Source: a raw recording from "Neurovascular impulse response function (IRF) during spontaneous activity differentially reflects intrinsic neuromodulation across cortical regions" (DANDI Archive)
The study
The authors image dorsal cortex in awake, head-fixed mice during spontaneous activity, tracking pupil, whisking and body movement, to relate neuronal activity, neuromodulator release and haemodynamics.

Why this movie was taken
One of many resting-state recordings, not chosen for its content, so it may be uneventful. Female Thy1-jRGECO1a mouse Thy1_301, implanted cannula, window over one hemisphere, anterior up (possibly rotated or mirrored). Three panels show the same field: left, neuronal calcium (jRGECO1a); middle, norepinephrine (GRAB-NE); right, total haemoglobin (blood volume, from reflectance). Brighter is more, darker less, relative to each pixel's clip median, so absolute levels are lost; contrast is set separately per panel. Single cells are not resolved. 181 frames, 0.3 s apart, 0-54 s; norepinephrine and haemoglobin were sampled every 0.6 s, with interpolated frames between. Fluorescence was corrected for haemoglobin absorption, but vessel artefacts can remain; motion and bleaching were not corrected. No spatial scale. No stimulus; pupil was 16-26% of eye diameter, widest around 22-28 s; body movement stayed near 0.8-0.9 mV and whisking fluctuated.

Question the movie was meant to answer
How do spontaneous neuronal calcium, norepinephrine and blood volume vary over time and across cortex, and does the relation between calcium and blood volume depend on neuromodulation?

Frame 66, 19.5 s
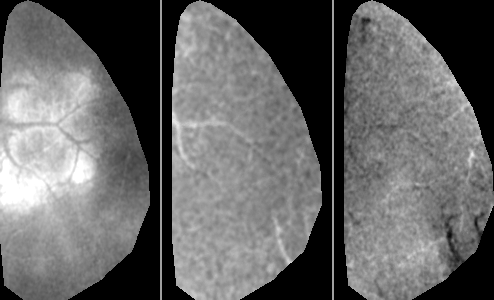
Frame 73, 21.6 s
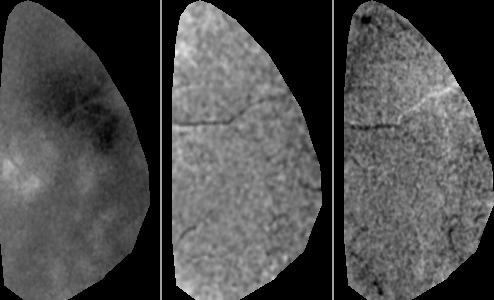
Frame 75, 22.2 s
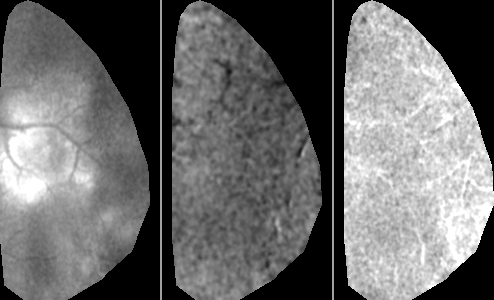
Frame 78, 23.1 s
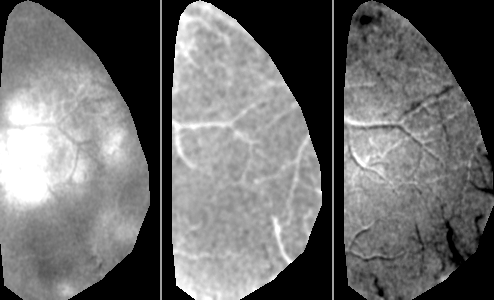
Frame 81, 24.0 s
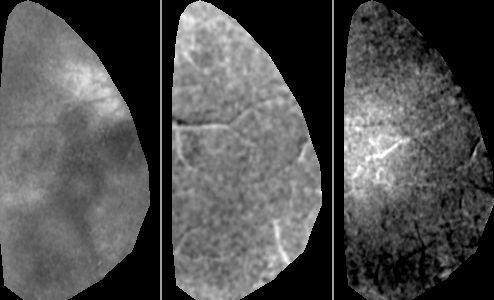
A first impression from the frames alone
Mediocentral network has separable parts: surround-weighted bursts early, core-weighted activity late. At 19.5 and 22.2 s pyramidal cells around the round core are more active than the core. At 46.2 and 54.0 s a sharply edged, D-shaped part of the medial core is active while the frontocentral surround is mostly quiet, and 39.0 s looks like a weaker, rounder version. The 46.2 s picture is the tail of a full burst, but the 54.0 s one appears without a strong surround. The outline is so repeatable that this is probably two or more coupled modules, such as neighbouring body-part or motor and sensory fields, whose balance shifts with state or time, rather than one ensemble of varying strength. Different thalamic inputs to each part could give the same result.

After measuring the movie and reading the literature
Resting cortex bursts: two fields, wrongly split
In one resting mouse, medial cortex was sometimes active while the frontal cortex next to it was quieter, in all three recordings examined, but the active area is not the round "core" outlined by vessels, it does not take over late in the clip, and maps of such fields are already standard.

The reader saw bursts in medial cortex sometimes weighted to surrounding tissue and sometimes to a 'round core', and proposed separable modules whose balance shifts with state or time. No atlas, sensory map or full session was available, so what these areas are, and what drives them, is untested. Everything below comes from three 54 s clips of one mouse, with two other mice looked at only by eye.

The pictures are real. At 19.5 s posteromedial and frontocentral patches exceed the core (8.4 and 6.5 against 6.1% dF/F); at 46.2 and 54.0 s a D-shaped area is active while frontocentral cortex is quieter. But they do not divide cortex along one line. The round outline is a ring of vessels. The D covers the ring's medial half and runs into the posteromedial patch that the reader counted as surround. Its edge, x 47 in both frames, crosses the inside of the ring.

How firm is that edge? My first test chose frames by a step across it, which was circular. Choosing instead by medial-over-frontal excess, only 25 of 83 frames in three movies have their steepest fall there (chance about 15%). In the mean contrast it lies at x 47 and 46 in two movies, and at 44 but poorly fixed (42-66) in the third. Correlation-boundary maps favour x 60-68. A moving gradient is therefore not excluded. The step is mainly in calcium: 0.99 +/- 0.11% dF/F against near zero in haemoglobin, which follows later; norepinephrine carries a small one.

Separation is modest. Medial and posteromedial parts correlate at 0.94, the lateral ring half goes with frontal cortex (0.92), and a shared signal takes 50-68% of variance. Posteromedial cortex is often active without the core (21, 6 and 21 frames), the core rarely without it (2, 2, 3).

The time claim fails in 3 of 3 movies; medial-dominant frames are commoner early here (14 against 7). There are no two modes (9 of 9 tests) and no pupil relation. Whisking tilts the balance in 2 of 3 recordings, a lead only.

The best account is several coupled fields recruited in continuously varying proportions. 'More than one part' is supported; core/surround identity, early/late shift and state switching are not. Repeatable parcels from widefield calcium are already described, nearest in PMC10120783 and, in a Thy1-jRGECO1a mouse, PMC7179949. The record does not mention this; the paper was not found. Scored low.

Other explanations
1. Vessel shadow or haemoglobin correction error. Explains the ROUND outline. For the D edge about 7%: no comparable vessel there and HbT step near zero in the same frames. Against dismissing it fully: GRAB carries a small step (0.067 +/- 0.026% dF/F), 7% of calcium, peaking about 0.3 s later; real release, crosstalk or residual correction are not separated.
2. Fixed regional gain (expression, optics). Not enough: frame 66 has no step at x 47 (6.2 to 5.9), and of frames with balanced medial and frontal activity 5 of 21 fall there. About 5%.
3. One ensemble whose ratio follows burst size. The balance is continuous and unimodal. Alone it does not give 21 medial-dominant and 9 reversed frames. About 15%.
4. A smooth gradient or moving hot spot, no fixed border. The edge wanders from frame to frame, so about 20%.
5. State switch. Pupil: no relation (all p at least 0.17). Whisking: medial-minus-frontocentral rises with it in main (rho 0.55) and rec_16137793 (0.41), not rec_16137811 (-0.01). Unresolved.
6. Different thalamic inputs. Not testable.

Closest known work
Nearest: PMC10120783 (opened, passages): widefield calcium in mice; spatial ICA gives 32 functional nodes consistent across mice, in M2, M1, S1, parietal, visual and retrosplenial cortex. Same: repeatable parcels of somatomotor cortex from calcium covariation. Differs: locomotion; not this border. Left as new: only where one border lies in one mouse relative to its vessels.
PMC7179949 (opened): LocaNMF, including a Thy1-jRGECO1a mouse; several components per atlas area, not confined to atlas borders, with different time courses, similar across sessions. Differs: mostly task data; method paper.
PMC11116703 (opened): group ICA including awake mice; 21 components, 3 somatomotor. Differs: anaesthesia comparison.
PMC5328594 (opened): spontaneous mesoscale motifs and sub-networks. Differs: spike-triggered maps.
PMC5648115 (opened): awake functional connectivity in Thy1-GCaMP6. Differs: in the passages read, no subdivision of medial bursts.

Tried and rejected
Early-versus-late shift: rejected. Bimodality: rejected, 9 of 9 tests. Pupil: none. 'Core' as a functional unit: rejected for frames 155 and 181. My own claim that the edge sits at x 48 in all three movies: withdrawn as circular and replaced by a check. My claim that NE shows no step: corrected to a small one. Order of recruitment: all pairs peak at zero lag at 0.3 s sampling. Whisking: unresolved. HbT crop in checks starts about 9 px early in all movies alike; checks use the right crop. NMF did not give the D as its own component; its medial component includes frontal tissue. HbT step not tested in the other two movies.
Processing: smoothing of 0.8-1.5 px blurs edges and cannot make one; median subtraction removes fixed brightness but not fixed gain (see rival 2); display clipping distorts frames 77-79; taking 54 s of a 600 s session limits any claim about time or state.

